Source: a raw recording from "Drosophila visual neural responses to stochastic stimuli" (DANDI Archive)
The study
The authors image neurons of the motion-detection circuit in the optic lobe of living Drosophila by two-photon microscopy during visual stimulation. They alter ion channel expression in single cell types to ask how the timing of excitatory and inhibitory inputs sets the speed tuning of the direction-selective T4 and T5 cells. Mi1 is an excitatory medulla input to T4.

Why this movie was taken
It is one of many recordings of Mi1 axons, from NaChBac flies and from control flies, collected to measure visual responses of this cell type. This female expresses the bacterial sodium channel NaChBac in Mi1. Single grey panel: GCaMP6f fluorescence in Mi1 axons (930 nm excitation), brighter when calcium rises. The clip covers 0 to 59.69 s in 195 frames, about 0.31 s apart, each averaging 4 raw frames (2173-2952 of 11577). Times assume 13 Hz; the series header says 3 Hz, taken to be an error. Frames appear already motion-corrected, so black margins and jumps may occur; 1 px smoothing, fixed contrast, no bleaching correction. Horizontal stripes or uniform flicker are probably stray stimulus light. The stimulus shown during this clip and the scale are not stored; the view may be rotated or mirrored. The excerpt was not chosen for its content and may be uneventful.

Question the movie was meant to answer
Does calcium in the Mi1 axons change during the session, and if so where, when and how quickly?

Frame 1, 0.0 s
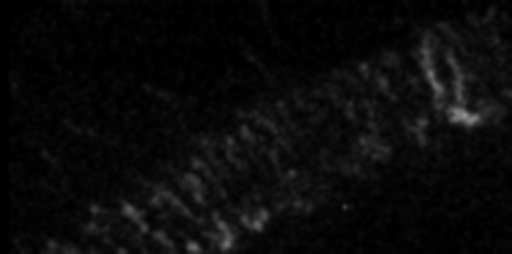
Mi1 neurons repeat once per visual column across the medulla, and the roughly parallel, patchy processes lined up along the oblique band are probably their axons crossing the neuropil side by side. In earlier work, light increments relieve Mi1 of glutamatergic inhibition from L1; Mi1 depolarises, calcium enters its terminals, and acetylcholine is released onto T4 dendrites in medulla layer M10. T4 compares this excitation with differently timed inputs to compute direction. Mi1 normally signals largely with graded voltage. This fly's Mi1 cells also carry NaChBac, a voltage-gated sodium channel that opens at modest depolarisation and inactivates slowly, so it could amplify or prolong depolarisations, or change their timing. GCaMP6f follows the resulting calcium, smoothing it over hundreds of milliseconds.

At this moment most columns are dim, suggesting low calcium in much of the array. Two neighbouring processes stand out, with a brighter swelling at one end that is probably a terminal in the deep layers, and a second group of modestly bright patches lies at the opposite end of the band. These could be columns with raised calcium, but stronger indicator expression or a better fit to the focal plane would look the same. One frame cannot separate these; only changes over time within the same axon can.

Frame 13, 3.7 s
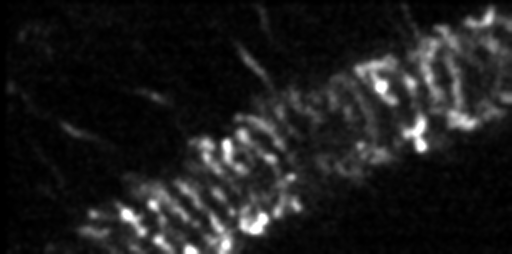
Calcium in the Mi1 axons rises and falls column by column. The pair noted earlier and a cluster near the opposite end both jump within one 0.3 s step at the start. The pair flashes again at 1.2 and 2.2 s, almost vanishes by 3.1 s, and peaks higher at 3.4 s together with some mid-array axons. At 3.7 s the pair is already falling, while a forked, probably deep terminal goes from faint to among the brightest and many other columns flare. Such swings within the same axons mean expression alone cannot explain their brightness. Because groups peak at different times while staying in place, a focus shift is also a poor explanation, though it could add to the field-wide dimming at 3.1 s.

Thin fibres outside the neuropil, probably neurites leading to Mi1 cell bodies, also brighten, and not in unison, so calcium rises beyond the terminals.

Rises take a frame or less, and the pair's early flashes lose about half their signal in the next frame, partly set by GCaMP6f. Local contrast steps probably drive individual columns; NaChBac may sharpen or spread the response, but this fly alone cannot show that.

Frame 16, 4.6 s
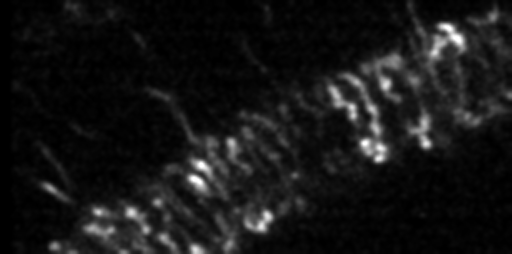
The Mi1 array passes out of its shared flare and into calcium rises confined to a few columns. Most axons dim from 3.7 to 4.3 s, as expected if the drive ends and calcium is pumped out faster than it enters, with GCaMP6f unbinding slowing the apparent decay. The forked terminal fades but stays visible.

Against this decline, two axons inward of the forked terminal, with a clustered deep terminal of their own, brighten, mostly between 4.3 and 4.6 s. Axon and terminal rise together at this frame rate, consistent with depolarisation spreading along the cell. In the same step a distal arbor above the first pair flares while the pair's own shafts stay dim, as do two patches farther along the array. Local luminance increments are a plausible cause.

A thin neurite leading to each of these distal structures brightens in the same frame: one meets the arbor, and a curved one meets the two patches. Each neurite and its arbor are therefore probably parts of one cell, and the arbor probably belongs to a column other than the pair.

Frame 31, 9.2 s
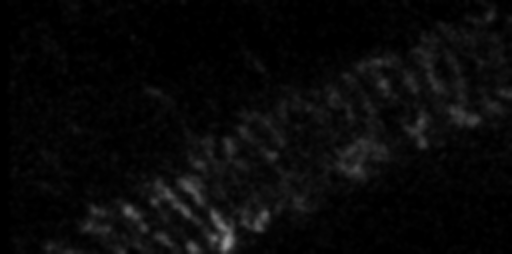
The Mi1 array settles toward low calcium, with brief local rises passing between columns. The inner axons beside the forked terminal lose much of their signal by 5.5 s, as expected if entry has fallen below extrusion. As the distal arbor fades, the first pair below it and its deep terminal brighten. That lag is too long for voltage spreading within one cell, so arbor and pair are probably different cells.

The pair dims by 6.2 s, peaks higher with its terminal at 7.4 s and falls again by 8.6 s: the same column can be re-excited within about 2 s. A separate deep terminal between the mid-array and far columns stays high from 5.8 to 6.8 s, then declines unevenly. The forked terminal and its distal patches flash at 8.3 s, and far shafts brighten at 8.3 and 8.9 s. Successive local luminance changes probably drive this mosaic.

By 9.2 s nearly everything is dim. The inner axons' terminal then looks broad and indistinct, which low calcium alone could produce. NaChBac's role remains untestable here.

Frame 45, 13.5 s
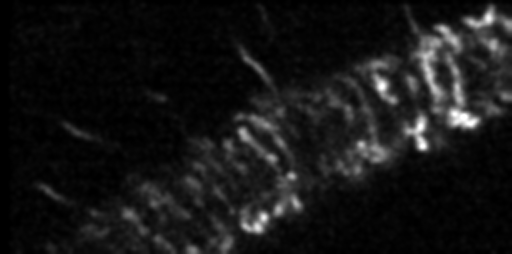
The Mi1 array moves from sparse, local calcium rises into another shared flare. By 9.8 s the first pair brightens almost alone; it is nearly silent at 10.8 s, returns just as strongly at 11.1 s and again at 12.3 s, then fades by 13.2 s. Both shafts and the terminal change together each time, so they may be two branches of one Mi1 cell or neighbours under common drive.

In the single step to 13.5 s this pair, the forked terminal and mid-array axons with their deep terminals rise together, while columns at the opposite end stay dim. Probably a luminance increment covered part of the visual field; NaChBac could amplify such responses, but this cannot be judged here. The flare comes about 10 s after the one at 3.4-3.7 s, though two events cannot establish a rhythm.

A neurite near the pair's distal end appears now but not during the pair's solo flashes. It lights up with the distal arbor above the pair, as at 4.6 s, so it probably serves that arbor's cell.

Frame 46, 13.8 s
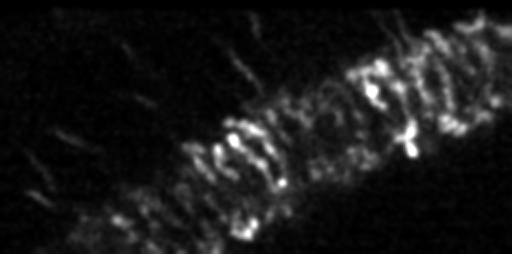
The shared flare passes on within one frame, as calcium falls in some Mi1 columns and keeps rising in their neighbours. The pair dims along both shafts and at the terminal, while the forked terminal and its distal patches brighten. A thin shaft now links the forked terminal to a bright distal patch, so this terminal probably belongs to that axon, lit along its length. In mid-array, two or three axons brighten strongly, and others beside them, toward the dimmer end, join in. The flare is therefore made of overlapping responses with different timing, as expected if luminance changes differ between columns. The pair also fell as the forked terminal rose at 3.7 s, so these neighbours may respond in a set order.

The tissue has shifted sideways, so the plane may have moved too. Some mid-array deep terminals fade while nearby axons brighten, which could reflect that movement or different cells. The rise along the linked column and the opposite change in the pair still point to calcium.

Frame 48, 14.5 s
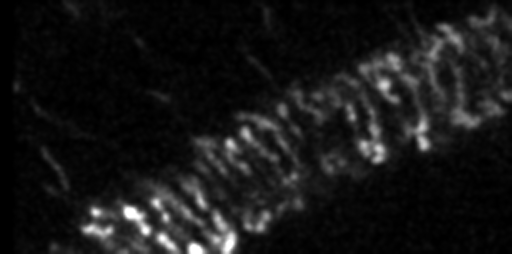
Calcium leaves the columns that led the last flare and rises in two other groups of Mi1 axons. The column with the forked terminal and its distal patches lose signal by 14.2 s, as do the mid-array axons by 14.5 s. Movement blurs 14.2 s, but they stay dimmer once detail returns at 14.5 s, so calcium probably did fall, with extrusion outpacing entry.

Meanwhile the far columns that stayed dim at 13.5 s become the brightest in view: one deep terminal begins rising by 14.2 s, and shafts and terminals of several neighbours flare by 14.5 s. The two inner axons beside the forked terminal also brighten along their shafts to the deep terminals.

Pair first, then the forked and mid-array columns, then inner axons and far columns is roughly the order seen from 3.4 to 4.6 s. A luminance pattern with a set spatial order would explain this better than unrelated local changes, but the jump between separate places argues against one edge sweeping the retinotopic map. A plane shift hardly explains such a strong regional flare.

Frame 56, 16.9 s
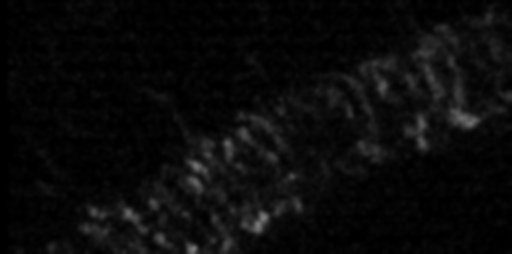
Calcium drains from the far columns, and activity passes to their mid-array neighbours. The far flare holds through 14.8 s but has largely collapsed by 15.4 s, as expected if drive ended and extrusion took over. Several mid-array axons then begin rising at 15.7 s and peak at 16.0 s, together with a deep terminal probably belonging to them. They fade more gradually, remaining visible at 16.9 s, perhaps because of GCaMP6f unbinding or a prolonged depolarisation; NaChBac could contribute, but this is untested here.

A neurite joining this group's distal end brightens and fades with it, which favours calcium spreading beyond the axon over a focus change. The forked terminal also rises by 16.0 s, while a column with a deep terminal toward the opposite end stands out most at 16.6 s. Columns between these groups stay dim, so separate local luminance changes still fit better than one continuous sweep. Field-wide dimming at 15.4 and 16.9 s may include some axial movement.

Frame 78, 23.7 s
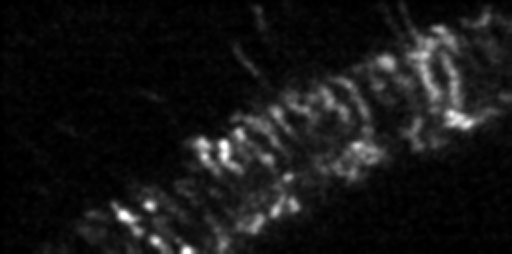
Mi1 calcium swings between three widespread flares and near-silence, with a different set of columns taking part each time. At 18.2 s the pair and several far-end axons surge. Nearly all columns are dim by 20.3 s, yet the pair and terminals remain recognisable in place, so low calcium explains this better than a large focus shift. At 20.6 s the pair flashes almost alone. By 21.5 s the far columns, the pair, a deep terminal beside the far columns and two mid-array axons rise; all fade by 22.5 s. At 22.8 s the forked terminal and its distal patches flash while the pair stays low. The pair then returns at 23.4 s, and by 23.7 s activity has spread through mid-array and its deep terminals.

The pair joins all three wide flares, both shafts and the terminal together, but pair and forked column also flash separately. A field-wide luminance component on top of local increments would explain both. Renewed L1 inhibition in darkness could produce the troughs.

A neurite outside mid-array brightens at 22.5 s while most axons are quiet, probably because its column lies mostly outside the plane.

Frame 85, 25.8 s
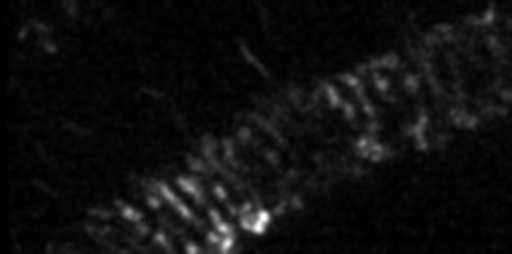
Calcium leaves the pair with the clustered terminal as the neighbouring column takes over, and a new local flare later starts near the far end. Between 23.7 and 24.0 s the pair's shafts and terminal dim together, while the forked terminal and patches distal to it brighten. These hold through 24.3 s, then fade. The same handover occurred at 13.8 s, so these neighbours probably see luminance changes at slightly different times.

Most of the array is quiet by 25.2 s, although a mid-array axon and its mottled deep terminal decline more slowly. A deep terminal toward the far end flares at 25.5 s, and several nearby shafts and another terminal follow at 25.8 s. The terminal may belong to a different, earlier-driven column, or its shaft may lie outside the plane. The pair stays silent, so far columns can flare without it, favouring local drive here.

Neurites and faint structures outside the neuropil come and go, so slight axial movement may contribute, but it hardly explains opposite changes in neighbouring columns.

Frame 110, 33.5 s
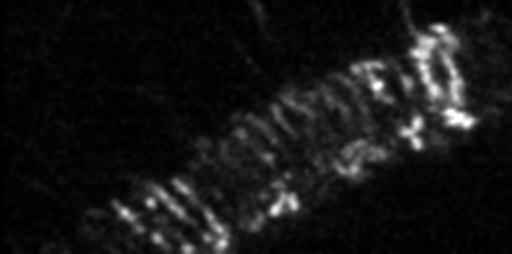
Mi1 calcium falls to near-silence across the array, then returns in selected columns, ending in a flare led by the pair. The far flare fades by 27.1 s, the pair flashes at 27.4 s, and a wider rise follows at 28.3-28.6 s, including mid-array axons and the forked terminal. By 29.5 s axons and neurites alike are dim. Withdrawn drive, perhaps renewed L1 inhibition, is likely, though slight defocus could add to it.

The pair then fires three separate bursts, peaking at 30.5, 32.3 and 33.5 s. Each rises within a frame or two along both shafts and terminal and falls well below half before the next, so repeated luminance increments fit better than one sustained depolarisation. At 30.5 s the pair is nearly alone. Far shafts flare at 31.1 s, collapse by 32.3 s and return at 33.5 s, so their drive differs. The deep terminal beside them changes little, supporting its belonging to another column.

At 33.5 s the forked terminal and its distal patches are rising with the pair. The distal arbor above the pair and its neurite light up together, as at 13.5 s, so calcium rises beyond the axon in that neighbouring cell.

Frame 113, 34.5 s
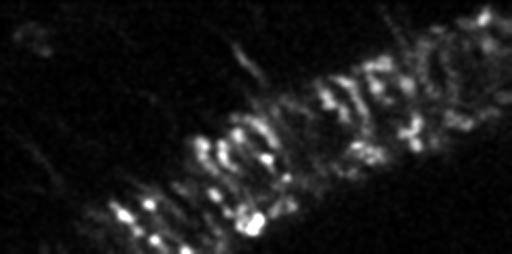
Calcium drains from the pair and builds in other columns on both sides. Both shafts and the terminal dim steadily from 33.5 to 34.5 s, most of the loss coming within 0.7 s, as expected when entry stops and extrusion and GCaMP6f unbinding set the decay. The forked-terminal column peaks at 33.8 s and then falls to a plateau, so the pair-to-neighbour handover recurs, again with a lag of about 0.3 s.

The inner axons and their deep terminal then strengthen by 34.2 s, when a patch beyond the pair also appears. By 34.5 s a mid-array group and a nearby deep terminal flare. The handover now falls near 3.7, 13.8, 24.0 and 33.8 s, about 10 s apart, so a repeating luminance pattern with a set order between these columns explains it better than unrelated local changes. Activity still jumps between separate groups, so one travelling edge is not required.

At the far end, the long shafts fade while a beaded neighbour dims and recovers. A neurite and a faint, possibly somatic ring emerge outside the neuropil; the tissue shifts sideways during the flare, but that cannot produce the opposite changes in adjacent columns.

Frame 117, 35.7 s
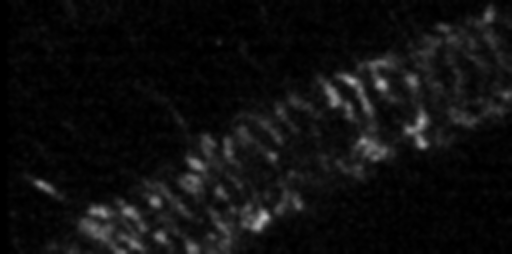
Calcium drains from the mid-array Mi1 axons while drive shifts to columns on their far-end side, at a lower overall level. The mid-array shafts lose signal at each step from 34.5 s and are faint by 35.7 s, as expected once entry falls below extrusion. Their neighbouring deep terminal also declines at each step, but more slowly, staying bright until 35.4 s. It may belong to another column or clear calcium more slowly.

Against this decay, a previously dim column at the far end rises by 35.1 s, and two distal patches beside the mid-array group brighten by 35.4 s. The curved neurite running to those patches peaks with them and then fades, as at 4.6 and 16.0 s, which makes it likely to be part of the same cell; another, pointing toward the far-end column, stays bright through 35.7 s. Local luminance increments probably drive both groups.

The pair was already low at 34.5 s and falls to near its resting level, while the forked terminal declines slowly from its plateau, so columns are still driven differently. General dimming at 35.7 s fits reduced common drive.

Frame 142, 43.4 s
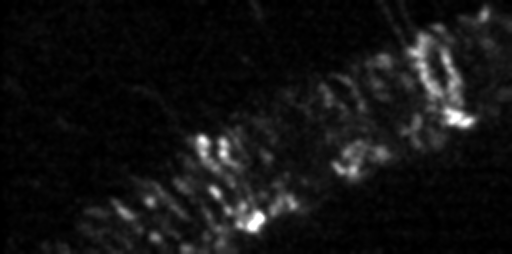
The pair fires repeated calcium bursts, and the last coincides with a mid-array flare. It peaks at 36.3 s and is decaying by 36.9 s, is faint at 38.2 s, strong again at 39.1 s, rises at 41.2 s, is low at 42.2 s and brightest at 43.4 s, shafts and terminal together.

Far columns follow their own course: beaded shafts peak with the pair at 36.3 s and again at 38.2 s while the pair is low, then neighbouring shafts brighten at 39.1 s. Two mid-array axons rise by 40.9 s, collapse at 42.2 s, and return with a deep terminal at 43.4 s. A common luminance component could produce the shared trough and recovery, with local input selecting columns.

Two neurites reach the neuropil edge near the pair's distal end at 43.4 s. Neither appears when the pair flashes strongly at 39.1 s, so they probably lead to neighbouring cells and do not show whether the pair is one cell or two. Another neurite is bright at 38.2 and 42.2 s while nearby axons are quiet, so its column probably lies outside the plane.

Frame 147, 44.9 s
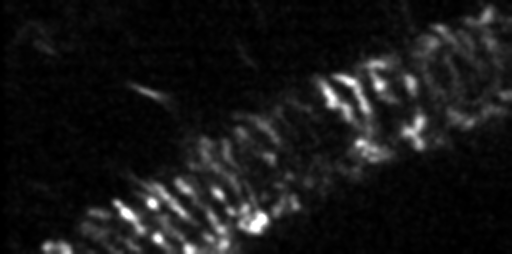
Calcium drains from the pair with the clustered terminal, moves into the columns inward of it, then surges at the far end. Both shafts and the terminal lose most of their signal by 44.0 s. The forked terminal and its distal patches rise by 43.7 s and stay high, while the next two axons inward keep gaining calcium to 44.9 s, suggesting continued drive. Mid-array, the two bright axons fade as their neighbours and a deep terminal rise and then decline.

Far shafts stay dim until 44.6 s, then many flare within one frame. A straight neurite pointing toward the mid-array and far columns brightens sharply too, so calcium probably rises beyond the axon.

The pair-to-fork handover has now occurred near 3.7, 13.8, 24.0, 33.8 and 43.7 s. The roughly 10 s spacing points to a repeating stimulus, although the later activity does not repeat exactly and the stimulus timing is unknown.

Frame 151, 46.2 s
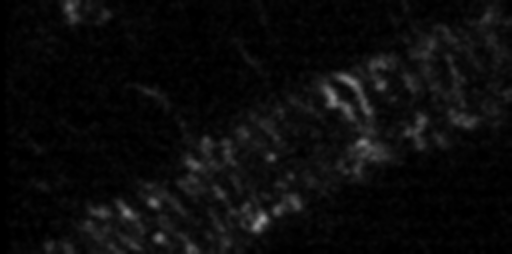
Calcium falls across almost the whole Mi1 array within about 0.6 s, ending the flare. Far shafts hold or still gain at 45.2 s, then drop steeply with the forked terminal and mid-array axons by 45.8 s, implying a shared loss of drive, perhaps renewed L1 inhibition. The two axons inward of the forked terminal dim too, but they and their deep terminal remain the clearest at 46.2 s, having started high or decaying more slowly. A NaChBac contribution is untested.

At 45.2 s the curved neurite and the two distal patches it meets at the border of the mid-array and far columns light up in the same frame, and they fade together. They have done so in each earlier appearance, so they probably belong to one cell. The straight stretch of neurite outside it was already bright at 44.9 s and has also flashed without the patches, so it is probably a second fibre with another source. A possible soma appearing at 46.2 s could reflect slight movement.

The far flare and collapse resemble those at 14.5-15.4 s, three 10 s intervals earlier, which fits the repeating stimulus suggested by the handovers.

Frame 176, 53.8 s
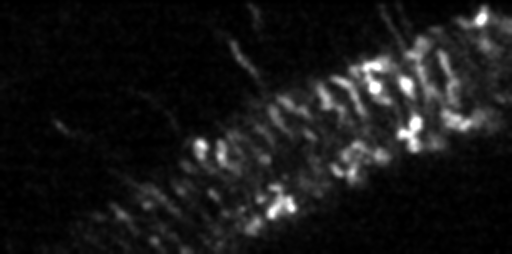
Mi1 calcium falls to near-silence, recovers in separate columns, then surges across most of the array. The pair and some far shafts peak at 46.8-47.1 s and dim by 48.6 s; far shafts rise again at 49.8 s without the pair, which flashes at 50.8 s. After another trough at 52.6 s, far shafts and the two patches met by the curved neurite rise at 53.2 s, with that neurite. The pair then peaks at 53.5 s, and the forked terminal and its distal patches become intense at 53.8 s, joined by the inner axons and mid-array deep terminals, while far columns stay weak. Shared depolarisation, perhaps from a luminance increment after L1 inhibition, could drive this; NaChBac's share is untestable here.

This is the sixth time the forked column has jumped one frame after the pair peaks, near 3.7, 13.8, 24.0, 33.8, 43.7 and 53.8 s. A stimulus repeating about every 10 s is now likely.

Two neurites again appear near the pair's distal end. They were absent when the pair flashed at 46.8 and 50.8 s, so they probably serve neighbours. The patches bright at 53.8 s belong to columns beside those met by the curved neurite, so its faintness then is expected.

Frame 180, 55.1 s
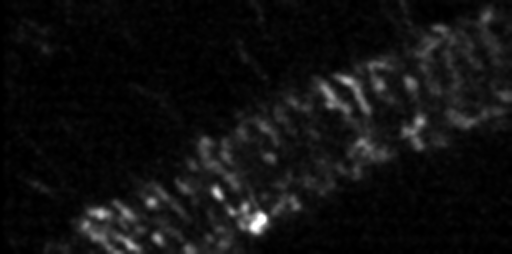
Calcium drains from the columns that led the surge while drive passes inward and to the far end. The pair with the clustered terminal has lost about half of its peak signal by 54.2 s and most of it by 54.5 s. The forked terminal and its distal patches fall in steps through 54.8 s, whereas the two axons inward gain calcium to 54.2 s and decay more slowly. Far shafts flare within one frame at 54.2 s, and a neurite pointing toward them brightens too. Almost everything dims by 54.8 s, suggesting a shared loss of drive, though slight axial movement could add to it.

At 55.1 s the outermost far shafts rise, and a deep terminal between mid-array and far columns rebounds strongly. A patch and faint beads now line up with it, probably its axon, so at 25.5 s that shaft may simply have been low in calcium.

Pair, forked column, inward axons, then far end resembles the order near 44 s, strengthening the case for a stimulus repeating about every 10 s. The far flare comes sooner here, so the repeat is inexact.

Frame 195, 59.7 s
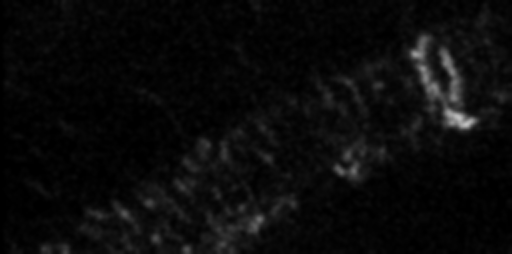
Calcium moves through three sets of Mi1 columns, falls to near-silence, then returns almost only to the pair with the clustered terminal. The pair rises by 56.0 s, peaking at 56.3 s as the deep terminal beside the far columns decays. By 56.6 s the columns between mid-array and far end surge, from distal patches along their shafts, and lose most of that signal by 57.2 s. The curved neurite stays in place, brightening and fading with the patches it meets, as it has throughout; this favours one cell and calcium spreading beyond the axon.

By 58.2 s the pair and different far axons rise, but nearly everything is dim at 59.1 s, probably reflecting shared withdrawal of drive, perhaps with slight defocus. At 59.7 s the pair's shafts and terminal recover together, with a weaker rise in a deep terminal inward, so drive is local again. The pair has flashed almost alone before, at 9.8, 20.6 and 30.5 s, while at 49.8 s it was low. The local flashes between the wide flares therefore follow the 10 s rhythm only loosely, and NaChBac's contribution remains unproven.

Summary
Mi1 neurons repeat once per visual column and, as known from earlier work, carry light-increment signals to T4 dendrites through graded depolarisation, calcium entry and acetylcholine release. Here GCaMP6f shows calcium moving through the array as a changing mosaic. At 0.0 s the pair with the clustered terminal stands out in a mostly quiet array. Wide flares follow near 3.4-4.6, 13.5-14.5, 23.7-24.3, 33.5-34.8, 43.4-45.2 and 53.5-54.5 s, about 10 s apart. In each, the forked-terminal column jumps one frame (0.3 s) after the pair peaks; the inner axons tend to rise later, and far columns join at varying delays. Between flares, columns flash separately: the pair nearly alone at 9.8, 20.6, 30.5 and 59.7 s, the forked column at 22.8 s. Near-silences at 20.3, 29.5, 52.6 and 59.1 s probably reflect withdrawn drive, perhaps renewed L1 inhibition. Shafts and terminals of a column rise together, as expected if depolarisation spreads along each cell. Field-wide and local luminance changes could together produce this pattern, but the stimulus is unknown.

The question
Yes, Mi1 axon calcium changes repeatedly throughout the clip, in shafts, distal patches and deep terminals across the array. Many rises finish within one 0.3 s frame. The pair's signal then decays with a time constant of about 0.55 s, near the limit set by frame interval and GCaMP6f; inner axons decline over 1 s or more, perhaps under continued drive. Opposite changes in neighbouring columns at 13.5-13.8, 23.7-24.0 and 43.4-44.9 s argue against focus or uniform stray light as the main cause, although the tissue shifts sideways during several flares. The far flare appears within a frame after 44.6 s and collapses by 45.8 s. The movie clearly answers whether and where, and partly answers when and how quickly, since stimulus latency and true kinetics are unavailable. It cannot show what NaChBac does; in Kenyon cells the channel lowered excitability [PMC12487611], so even the sign of its effect should not be assumed.

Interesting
1. A 10 s cycle accounts for about two thirds of the variance in array-wide signal. A repeating stimulus is likely: five other Mi1 recordings, two of them from control flies, show the same spacing, weakly in one control, which argues against a rhythm made by NaChBac. The flashes between flares repeat much less well, as locally random input would. Aligning the full recording to the stimulus log, and imaging in darkness, would test this.

2. Neurites outside the neuropil brighten with particular distal arbors: the curved neurite with the two patches it meets, and one near the pair with the arbor above it (correlation 0.94 each). Calcium signals therefore probably extend beyond the terminals within single cells. I am fairly sure of the signal and unsure whether NaChBac helps. Volumetric imaging with a calcium-insensitive marker, in NaChBac and control flies, would test it.

3. The pair's two shafts and terminal follow one another almost perfectly (correlation 0.98-0.99), whereas the pair and the forked column beside it hardly correlate (0.16). They are probably branches of one cell, or two cells seeing the same point of the stimulus. The neurites nearby stay dark during the pair's solo flashes and do not settle it. Single-cell labelling and receptive-field mapping would decide.

